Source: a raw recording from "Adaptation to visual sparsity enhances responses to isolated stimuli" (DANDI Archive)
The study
The authors image genetically targeted motion-vision neurons in the optic lobe of living, head-fixed flies by two-photon microscopy during light and dark patterns. They ask whether and how responses depend on stimulus sparsity, that is, whether contrast changes are rare and isolated or dense.

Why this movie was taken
It is one of many recordings collected to compare cell types of the ON (brightening) and OFF (darkening) pathways; it was not chosen for its content. It shows Mi1, ON-pathway medulla cells, expressing jGCaMP7b (R19F01 driver; brighter = more calcium) in a 2-7-day-old female, in one optical plane. Top: fluorescence. Bottom: change from each pixel's clip median (grey none, white brighter, black dimmer). This is the first minute of 15 min: 195 frames about 0.31 s apart, each averaging 4 raw frames (13 frames/s stated; the file also carries a conflicting rate of 3). Stimulus identity and times, scale and orientation are not recorded. Background was subtracted and both panels smoothed; large alignment jumps were undone in 90 raw frames. Remaining whole-image jumps are not neural activity, paired black and white edges may be tissue motion, faint stripes may be stray stimulus light, and speckle is photon noise. Bleaching was not corrected.

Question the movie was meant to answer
Does Mi1 calcium change during visual stimulation and, if so, where, when and in which direction?

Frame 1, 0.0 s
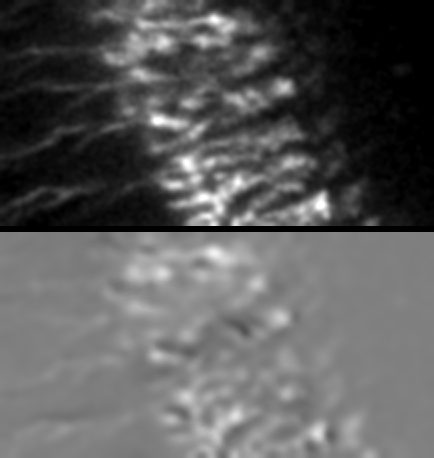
These are Mi1 neurons, columnar interneurons repeated roughly once per visual column across the medulla. From other work, each sends a fibre from its cell body into the neuropil and arborizes mainly in layers M1, M5 and M9-10. Photoreceptors hyperpolarize L1 when light increases, and L1 then releases less glutamate. The relief of inhibition that depolarizes Mi1 uses the glutamate receptor GluClα, but ON responses also need GABA acting through Rdl and survive loss of GluClα from single cell types (PMC6845231). Calcium enters, and Mi1 passes a cholinergic ON signal to T4 motion detectors (PMC5435463). The experiment asks whether that signal depends on how rare or crowded contrast changes are.

Here Mi1 arbors fill a band of neuropil with bright, knotted varicosities joined by roughly parallel processes, while thin, dimmer neurites leave one side. These are probably the cells' axon shafts, since in another Mi1 fly of this dataset similar fibres run toward a further patch of labelled arbor. The band is then probably the deep M8-10 arbor, the largest that Mi1 makes, though orientation was not recorded.

jGCaMP7b already shines in resting arbors, so brightness alone does not mean firing. Many varicosities sit above their own clip median, in scattered spots rather than one uniform rise. That fits modestly raised calcium in some columns, but unbleached indicator at the start would also look brighter. The paired light and dark edges, including those along the thin neurites, suggest slight tissue displacement. No response can be claimed yet.

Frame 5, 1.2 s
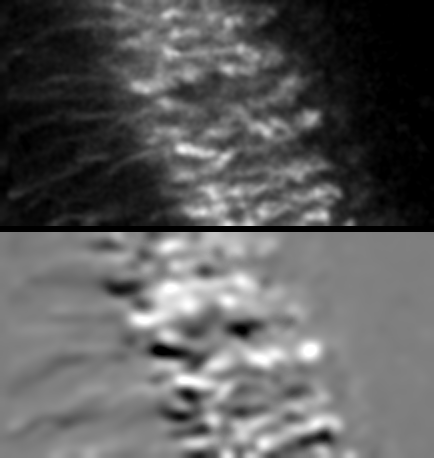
The Mi1 arbors shift together rather than showing a clear calcium response. Between 0.6 and 1.2 s the whole band, with its thin neurites, moves sideways and along its length while the varicosities keep their arrangement. The strong dark and light pairs mark where each arbor was and where it now lies. At 0.9 s both positions overlap, so the jump was faster than one averaged frame. The brain may have been tugged by a muscle contraction or gut movement, common in head-fixed flies, but a leftover alignment error would look the same. The neurites also look fainter and differ in detail, which may mean the optical plane changed slightly.

The quieter stretch before the jump says more about calcium. By 0.3 to 0.6 s most arbors sat mildly above their median with few dark edges, so my earlier description of scattered columns now looks partly due to displacement. One row of varicosities brightened slightly by 0.3 s, then eased, too little to call a visual response.

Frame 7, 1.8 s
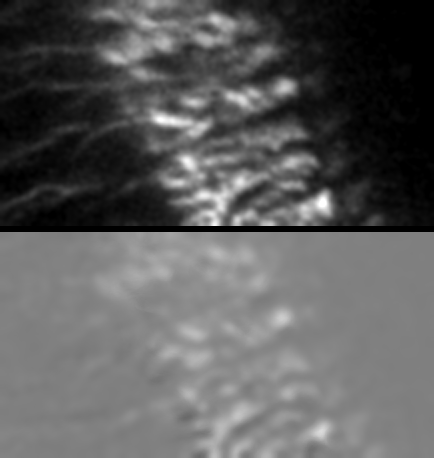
The Mi1 arbors are back where they started, so the displacement was a brief, reversible excursion of about a second. At 1.5 s the band is smeared, as expected if the tissue was still moving within that averaged frame. By 1.8 s the varicosities and thin neurites are sharp and in register again, and nearly all the dark and light pairs are gone. Calcium need not have changed to produce that large signal, which vanished as the arbors returned. The neurites' recovery favours a real, elastic tug on the brain with a passing focus shift, perhaps from a muscle contraction, although averaging misaligned frames could also have dimmed them.

What remains is mild elevation above the median in many varicosities, strongest in two clusters at the band edge opposite the neurites. This resembles the state before the jump, so it is probably a standing offset from slightly higher resting calcium or less-bleached indicator. A visually evoked ON response is still not evident.

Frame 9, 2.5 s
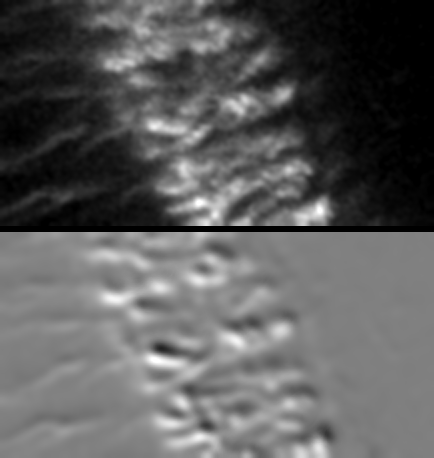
The Mi1 arbors are slipping again, so the return at 1.8 s was a pause rather than a lasting settling of the tissue. This shift is smaller and more gradual than the earlier jump: at 2.2 s only a few varicosities have faint dark and light borders, and by 2.5 s nearly every arbor has a pair, mostly with the same orientation. That shared direction fits the whole neuropil being carried mainly along the band, probably by slow brain movement. Separate calcium responses in individual columns would not line up this way.

The plane has probably shifted in depth too, because the thin neurites lose some of their bends and loops and the varicosities look more finely broken up. One varicosity cluster near the neurite side has dimmed, but leaving the focal plane could explain that as easily as falling calcium. The brightest spot at the opposite edge stays above its median, though its darkened upper border makes its strength unreliable. There is still no identifiable ON response.

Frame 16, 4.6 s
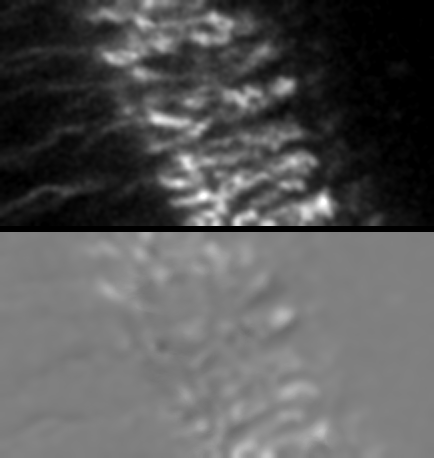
Calcium in the Mi1 arbors begins to fall at the very end of this stretch, after more than four seconds in which only the tissue's position changed. Followed through its displacements, the whole band stays about 15 to 20% above its median until 4.3 s. By 4.6 s, back in register, it is only about 6% above, and the thin neurites have gone from above to below their median. Blur or sideways shift moves light around but would not remove it from so many processes at once. A fall in light, raising L1's glutamatergic inhibition of Mi1, could do this, as could a brief change of depth.

The arbors are also displaced repeatedly. They were back in register by 2.8 s, drifted slightly at 3.1 s, blurred at 3.7 s, and by 4.0 s were shifted along the band and sideways, giving the strongest dark and light pairs of this interval. Excursions that recover within about a second suggest an elastic brain tugged intermittently, or alignment errors.

The quick recovery at 2.8 s means the shift I called slow brain movement was brief. The dimmed cluster near the neurites also recovers, so its loss was probably motion or focus. At 4.6 s what elevation remains is strongest toward the edge opposite the neurites, where one varicosity stays raised as before.

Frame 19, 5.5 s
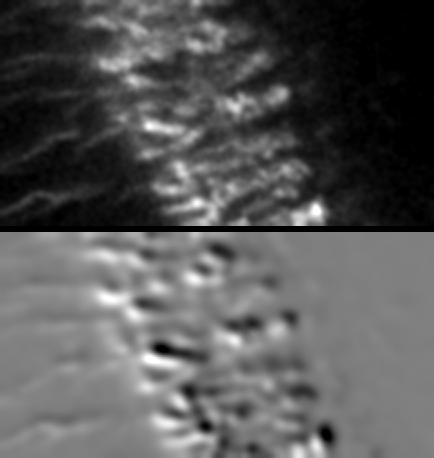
Calcium in the Mi1 arbors probably falls and then recovers here, beneath a displacement that hides it. Followed to their new positions, the arbors keep dimming until about 5.2 s, when the half with the persistently raised varicosity and the thin neurites are some 15% below median; the neurites were lowest at 4.9 s, when the tissue was still nearly in place. By 5.5 s most have recovered toward median, and the half with the ring-shaped arbor is above it. Neurites and varicosities change together, as they would if calcium changed throughout each Mi1 cell. A light decrease followed by a light increase would do this by strengthening and then relieving inhibition of Mi1, though stimulus times are missing and a passing depth change could add to it.

The displacement is separate. The arbors were nearly in place at 4.9 s, smeared at 5.2 s while moving, and sharp at 5.5 s but shifted toward the neurite side and along the band. The strong dark and light pairs follow from this: each arbor darkens where it left and brightens where it arrived. The varicosities keep their arrangement, so the same cells can still be compared. The thin neurites shift with them and stay distinct, so the plane moved mostly sideways, with less focus loss than in the first jump.

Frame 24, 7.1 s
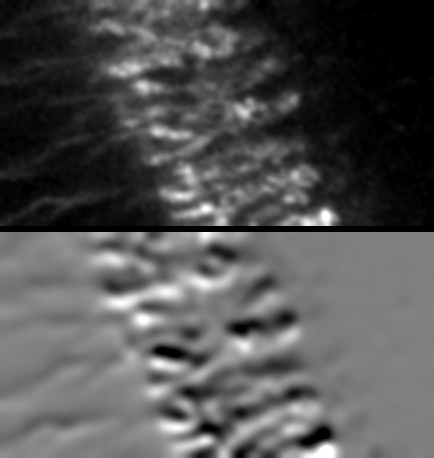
Calcium in the Mi1 arbors probably goes through a second rise and fall while the tissue stays displaced. Followed to their new positions, the varicosities in both halves and the thin neurites brighten together to a peak at 6.2 s, roughly 15% above median, then dim together. By 7.1 s the elongated varicosity is about 15% and the neurites about 20% below median, while the ring-shaped arbor's neurite-side neighbours lose less. The earlier peak was at 4.3 s, so the two are about 2 s apart. A repeating light increase and decrease would pace Mi1 like this; two cycles are too few to be sure.

The arbors hold still until 5.8 s, slip farther along the band from 6.2 s, then slide back away from the neurite side by 7.1 s. Lasting about 2 s so far, this excursion weakens my earlier picture of an elastic brain recovering within about a second; the tug may be sustained, unless alignment left an offset.

Part of the dimming may still be a depth shift, because an oblique process beside the elongated varicosity becomes clearer as the neurites fade. The varicosity at the band's edge opposite the neurites stays bright throughout, though it lies where the shift carries tissue into view.

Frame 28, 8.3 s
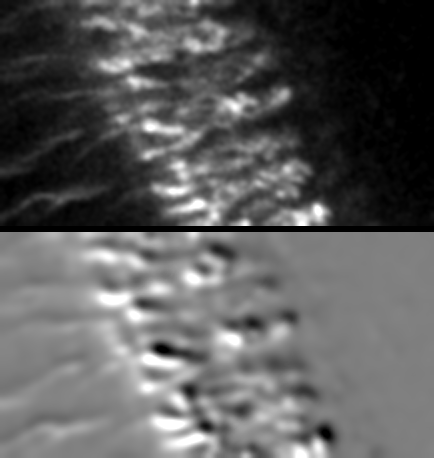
Calcium in the Mi1 arbors probably rises for a third time, peaking at 8.3 s, about 2 s after the 6.2 s peak. Followed through the displacement, the half with the persistently raised varicosity and the thin neurites climb from about 18% below median at 7.4 s to 12 to 17% above it at 8.3 s. The ring-shaped arbor's neurite-side neighbours rise from 10 to 23% above. Peaks at 4.3, 6.2 and 8.3 s are too regular for random tugs or slow resettling, which makes the shared calcium rise likelier than refocusing. Regular brightening of the screen, each time relieving L1's inhibition of Mi1, would give this rhythm, but without stimulus times that remains a guess.

The arbors remain displaced while this happens. They move and blur at 7.4 s, then creep back along the band while shifting toward the neurite side. The blur lowers contrast at the trough, and the fine processes sharpen as they brighten, so focus may exaggerate the change. It can't easily explain the timing. The elongated varicosity, which dimmed by 7.1 s and has recovered, follows the same cycle as its neighbours, so its loss was probably falling calcium rather than leaving the focal plane.

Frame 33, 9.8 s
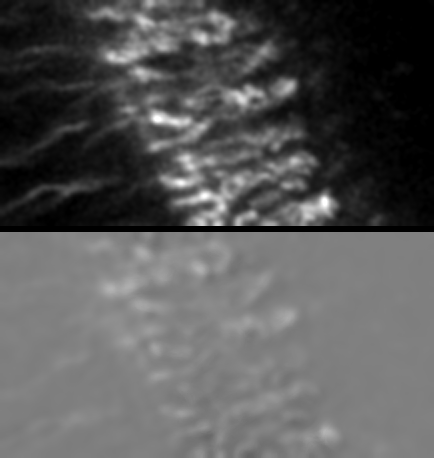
Calcium in the Mi1 arbors falls from its third peak and starts up again, keeping the 2 s rhythm. The varicosities are brightest at 8.3 s and dim steadily afterwards. Followed to their displaced positions, those in the half with the persistently raised varicosity reach their lowest near 9.2 to 9.5 s, about 10% below median, with the thin neurites a little lower. The ring-shaped arbor's half falls too but stays near or above median. By 9.8 s all are rising back through median. Falls lasting about a second fit calcium clearing from the cells after a light decrease; the related jGCaMP7f halves its signal in about 0.3 s in fly visual neurons (PMC10060165). Fibres and varicosities move together, and the timing continues that of the earlier peaks, so I now favour calcium over focus. The oblique process toward the opposite edge becomes clearer as its neighbours fade, so some depth drift is probably mixed in.

Between 9.5 and 9.8 s the arbors shift back into register without obvious smearing, either by quick elastic recovery or an alignment step. The strong light and dark pairs vanish. The mild elevation left at 9.8 s is an early part of the next rise rather than a resting state. A repeating ON response is now plausible, but stimulus times are missing.

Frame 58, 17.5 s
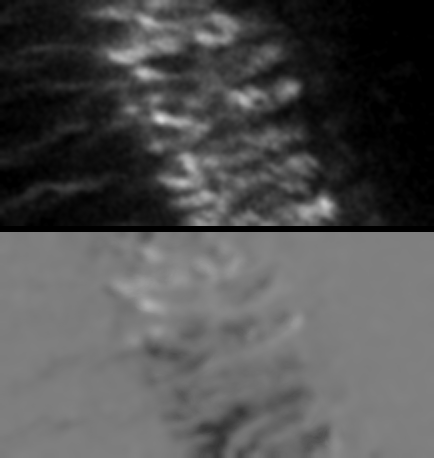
Calcium in the Mi1 arbors now rises and falls in a clear 2 s rhythm with the tissue in register, the strongest evidence so far for a visual response. Peaks fall at 10.2, 12.3, 14.5 and 16.3 s and troughs near 11.4, 13.2, 15.4 and 17.5 s, continuing the peaks at 4.3, 6.2 and 8.3 s. From trough to peak the half with the persistently raised varicosity brightens by about 30%, and so do the thin neurites, as expected if whole Mi1 cells depolarize. The ring-shaped arbor's half follows the same rhythm more weakly, about 12% on average, so it can look steadily raised while the other half dims.

The change scales with how much labelled arbor is present, and position does not follow the rhythm, which argues against motion or stray light. Light flashing on for about a second in every two would do this: brightening relieves L1's inhibition, and darkening restores it. In two other Mi1 recordings from their first minute, calcium or acetylcholine signals rise at nearly the same times, and in one of them stray light brightens in step with the peaks. The stimulus here is not recorded, but a light-driven ON response is now the best explanation. Lower responses around the ring-shaped arbor may mean those columns see less of the flash.

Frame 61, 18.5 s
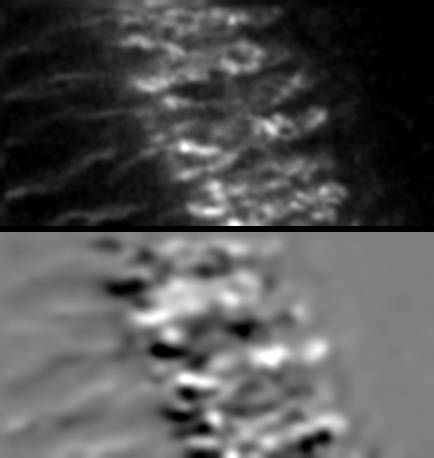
Calcium in the Mi1 arbors recovers from the trough at 17.5 s, before a large displacement makes the recovery hard to see. At 17.8 s the varicosities and thin neurites are sharp and aligned, and the elongated varicosity has regained much of its brightness. The neurites rise from about 20% to 7% below median in this single step. The trough came when the 2 s rhythm predicted it, so it was mostly falling calcium, deepened by blur. The far part of the other half, toward the persistently raised varicosity, is still about 15% low, so its columns probably recover slightly later.

The arbors then smear at 18.2 s and by 18.5 s lie sharply displaced away from the neurite side and along the band. The ring-shaped arbor, its neighbours and the neurites move together, so the strong light and dark pairs report tissue movement or misalignment rather than an ON response. Followed to their new positions, the elongated varicosity and most of the formerly dim half are back near or above median by 18.5 s. The persistently raised varicosity has been carried out of view and can't be judged.

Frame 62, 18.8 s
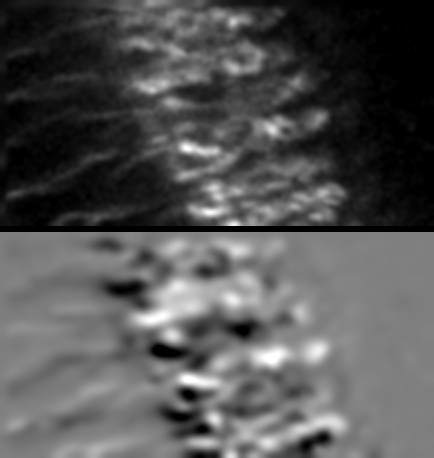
The Mi1 arbors hold their displaced position, with no calcium change that stands out over these 0.3 s. The varicosities, ring-shaped arbor and thin neurites stay almost exactly where they were at 18.5 s, and the light and dark pairs are nearly unchanged. The displacement was therefore quick and then paused, which fits a brief tug that is being sustained, or a held alignment offset. It resembles the one at 1.2 s in direction and nearly in size.

The broad elevation between the ring-shaped arbor and the neurite side lacks tight paired edges and could pass for an ON response. However, it is flanked by dark patches and also persists unchanged, so it probably reflects bright neuropil carried over what is usually a dimmer gap. The ring-shaped arbor and some fine processes soften slightly, no more than small focus changes or noise would produce. Followed to their displaced positions, the arbors that were dim at 17.5 s stay within a few percent of median, so their calcium has recovered and is steady for now.

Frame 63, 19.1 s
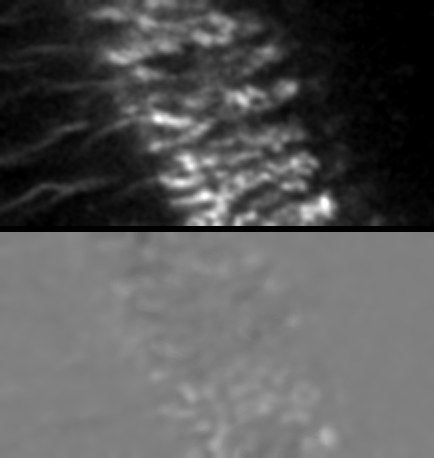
The Mi1 arbors are back in register and their calcium sits close to median in both halves. The half that dipped deepest at 17.5 s is now mildly raised, about 5%, strongest in the persistently raised varicosity and its neighbours. Followed through the displacement, most of that half had already recovered by 18.5 s and has stayed level since, so its calcium is holding rather than starting another sharp rise. The earlier peak came at 16.3 s, and one at about 18.3 s would have continued the rhythm; instead the level is flat, perhaps because the light has stopped changing. Stimulus times are missing, so that is a guess.

The broad elevation beside the ring-shaped arbor vanished as a dim gap returned there, confirming displacement rather than an ON response. The arbors returned sharply, without smearing, and kept their relative brightness, which favours an alignment step over an elastic tissue return, though a fast recoil between averaged frames could look the same.

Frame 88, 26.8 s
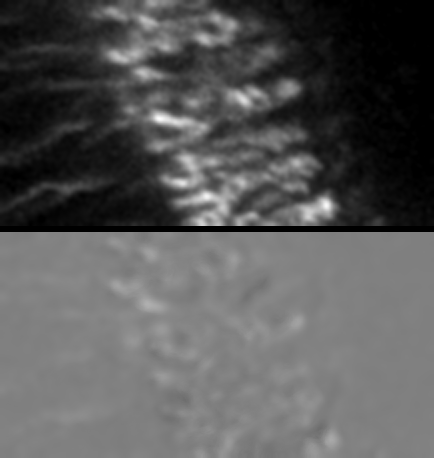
The 2 s calcium rhythm in these Mi1 arbors has stopped, and a slow, local decrease replaces it. The half with the persistently raised varicosity and the thin neurites stay within a few percent of median for the whole interval, with none of the earlier swings. That steadiness with arbors in register supports the view that the rhythm was driven by something outside the cells, probably flashing light.

The ring-shaped arbor's half, by contrast, dims gradually from about 19.5 s. It is deepest around 23 to 24.3 s, about 25% below median and more at the ring-shaped arbor itself. The patch is diffuse, few varicosities have paired edges, and arbors and neurites stay sharp. It shrinks by 25.5 s and is gone by 26.8 s, when several varicosities are mildly above median, perhaps a rebound. Allowing for the oblique run of the columns, the dimming crosses the band from neurite side to opposite edge, about 17 to 28% at each point. Whole columns therefore seem to change together.

Neighbouring columns view neighbouring points in space, so sustained darkening in one part of the visual field could lower their calcium; activating L1 lowers Mi1 calcium in layers 8-10 (PMC6079023). A change confined to certain columns argues against focus tilt, though doesn't exclude it. Without stimulus times the fall can't be called visual.

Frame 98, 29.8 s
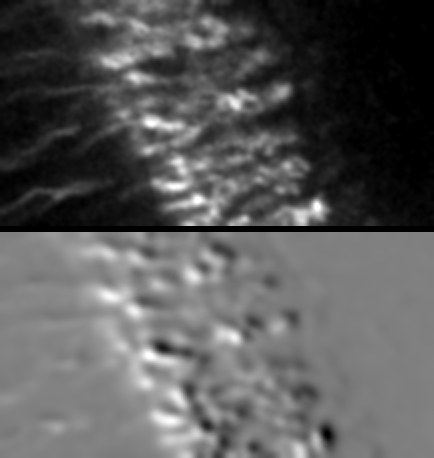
Calcium in these Mi1 arbors probably rises and then dips in sequence along the band, as if a moving edge crossed their columns. After a blurred shift at 27.4 s, the arbors are in register by 27.7 s. The ring-shaped arbor's half brightens first, about 20% above median at 28.0 s, the elongated varicosity and its neighbours at 28.3 s, and the far part of the other half as late as 28.9 s. A shallower dip follows in the same order: the middle of the band is below median at 28.9 s and the far end, with the persistently raised varicosity, at 29.5 s.

Because neighbouring columns look at neighbouring directions, light moving across the visual field would relieve and then strengthen inhibition of one group of Mi1 cells after another. That explains why the half that dimmed around 24 s is raised while its neighbour dips, without the two opposing each other. A travelling change is harder to get from a focus tilt, but the tissue moves at both ends of this stretch.

At 29.2 s the arbors streak sideways, and by 29.8 s they lie sharply displaced toward the neurite side. The strong light and dark pairs report movement; followed to their new positions, the arbors are mostly back near or slightly above median.

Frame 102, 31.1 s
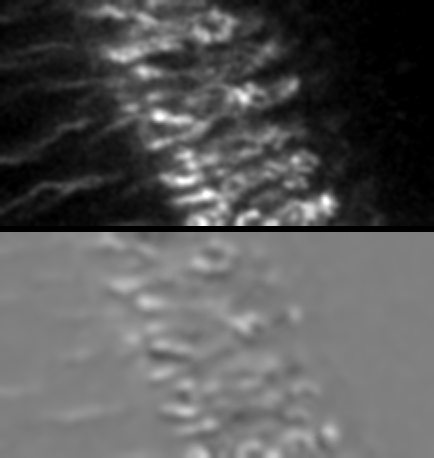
The Mi1 arbors return to register with no new calcium response, and the brief dip at 28.9 s has already passed. Followed to their displaced positions, the elongated varicosity and its neighbours were about 9% above median by 29.8 s, so their calcium recovered within a second of dipping. That is quick enough for an edge passing their columns, though the streaked images at 29.2 and 29.5 s make it uncertain.

The arbors hold their displaced position until 30.2 s. They are nearly in place by 30.5 s, soft at 30.8 s, and sharp by 31.1 s. Softening during the return fits tissue still settling, though averaging misaligned raw frames would also blur it. The elongated varicosity now has its light and dark edges reversed, so the arbors have probably overshot slightly.

Varicosities in both halves stand out more strongly at 31.1 s, but taken over whole regions their brightness is flat or drifting down since 29.8 s, by about 6% around the ring-shaped arbor. The thin neurites sharpen at the same moment. Better focus concentrates the same light into finer spots, so this apparent brightening is not a rise in calcium and no ON response is involved.

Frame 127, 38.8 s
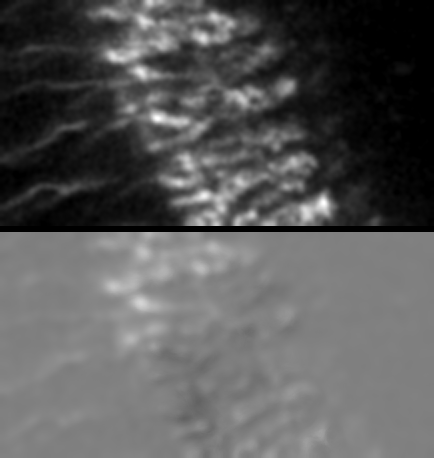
A wave of raised calcium passes along the Mi1 arbors at the end of this interval, ending a slow decrease in the ring-shaped arbor's half. That half drifts below median from about 32 s and is lowest, nearly 20% down and more at the ring itself, around 36 s, while the other half falls by much less. It is still low at 38.2 s, so the decrease lasts about 6 s. The dip at 35.1 s is less reliable because paired edges mark displacement.

At 38.2 s the far half is already about 12% above median. The elongated varicosity and the middle of the band peak at 38.5 s, and the ring-shaped arbor's half at 38.8 s, about 20% above, having climbed some 35% in 0.6 s. The far half has meanwhile slipped back below median. The two halves therefore differ because they respond in turn rather than in opposition. The order is the reverse of that at 28 s.

A bright edge moving across the visual field would relieve inhibition of neighbouring Mi1 columns one after another, so this is the clearest sign yet of a retinotopic ON response. Arbors brighten in place with few dark partners, and a wave is hard to explain by focus tilt, though the ring's filled-in centre suggests a slight depth shift too. Stimulus times are still missing.

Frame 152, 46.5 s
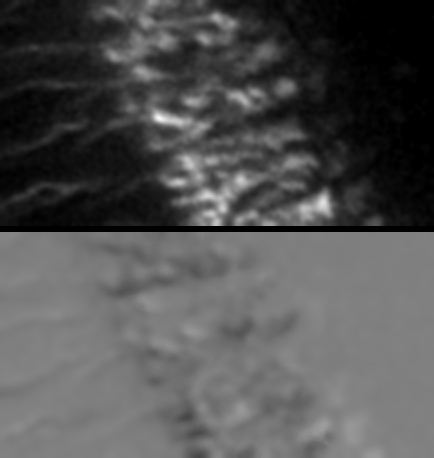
Calcium in the Mi1 arbors around the ring-shaped arbor falls back after the wave, quickly at first and then slowly. Its neighbours drop from about 20% to 5% above median between 38.8 and 39.1 s, then sit near 10 to 14% until 40.3 s before easing to median by about 42 s. The related jGCaMP7f halves its signal in about 0.3 s in fly visual neurons (PMC10060165), so the fast drop could be calcium leaving as a bright edge passes, but the plane softens in that frame and focus may exaggerate it. The slower plateau suggests calcium stays modestly raised for a few seconds, perhaps because the edge left brighter light behind it.

From 42.5 to 44.0 s, light and dark edges on the elongated varicosity and its neighbours indicate slight displacement, and the decline continues through it. By 46.2 s the ring-shaped arbor's half is about 20% below median, and the middle of the band and much of the far half are about 10 to 20% down as well. A broad light decrease could lower calcium in all these columns through L1. But the ring-shaped arbor breaks up, gaps darken, and faint structures brighten beyond the opposite edge, so a shift in depth probably contributes.

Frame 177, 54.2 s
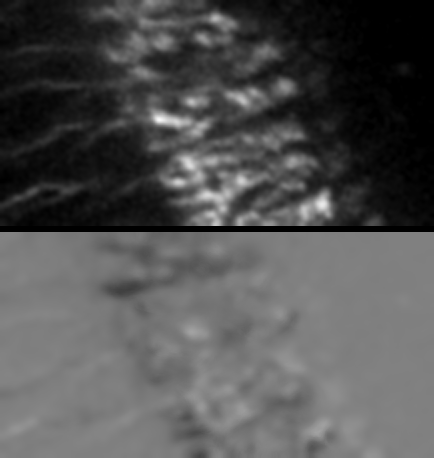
Calcium in the Mi1 arbors rises again along the band, in the same direction as at 38 s, and then falls slowly in the ring-shaped arbor's half. Much of the far half and the neurites are above median at 47.4 s, when the ring-shaped arbor's half is still low. The ring-shaped arbor reaches about 20% above median at 48.0 to 48.3 s, as most of the far half returns to or below median. The sequence is looser than before, and some varicosities carry dark edges at 47.7 s, so refocusing or slight displacement contributes. A bright edge crossing these columns in turn would explain the order.

The arbors at 48.9 s give a fairer view: few edges, and clear elevation in one neurite-side varicosity of the ring-shaped arbor's half. By 50.5 s most of the band is near median. From 51.7 to 53.8 s successive frames jitter slightly toward the neurite side and back, which leaves some paired edges.

Through that jitter the ring-shaped arbor's half keeps dimming, from about 8% below median at 52.9 s to more than 20% at 54.2 s, while the far half loses only about 7%. Sustained L1 inhibition of those columns could lower their calcium. However, they also look softer, and the pattern resembles 46.5 s, so the plane may partly have returned to that depth.

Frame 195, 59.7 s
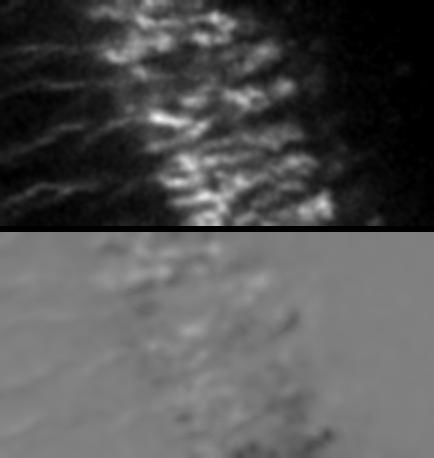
Two calcium changes now sweep along the Mi1 band in turn, a rise and then the deepest fall of the minute. The ring-shaped arbor's half is still more than 20% below median at 54.8 s. The ring-shaped arbor itself jumps to about 16% above at 55.1 s, the elongated varicosity to 13% above at 55.4 s, and the far end brightens by 55.7 s. Slight displacement adds paired edges to the first of these frames.

The fall follows in the same direction. The ring-shaped arbor's half is about 20% below median at 56.0 s, the elongated varicosity 28% below at 56.3 to 56.6 s, the far half 35 to 38% below at 56.6 to 56.9 s, and the once persistently raised varicosity 39% below at 57.2 s. It takes about 1.2 s to cross, with arbors close to register and few paired edges. By 56.9 s the ring-shaped arbor's half has already recovered, so the halves differ because they are at different points of one passing wave.

Light and then dark moving across the visual field would relieve and then strengthen L1's inhibition of successive columns, and this order is hard to get from motion or a fixed focus tilt. By 57.8 s most of the far half has recovered on its neurite side, but its opposite edge stays 12 to 20% low at 59.7 s, so bleaching or depth drift may contribute there. Without stimulus times the visual cause is inferred.

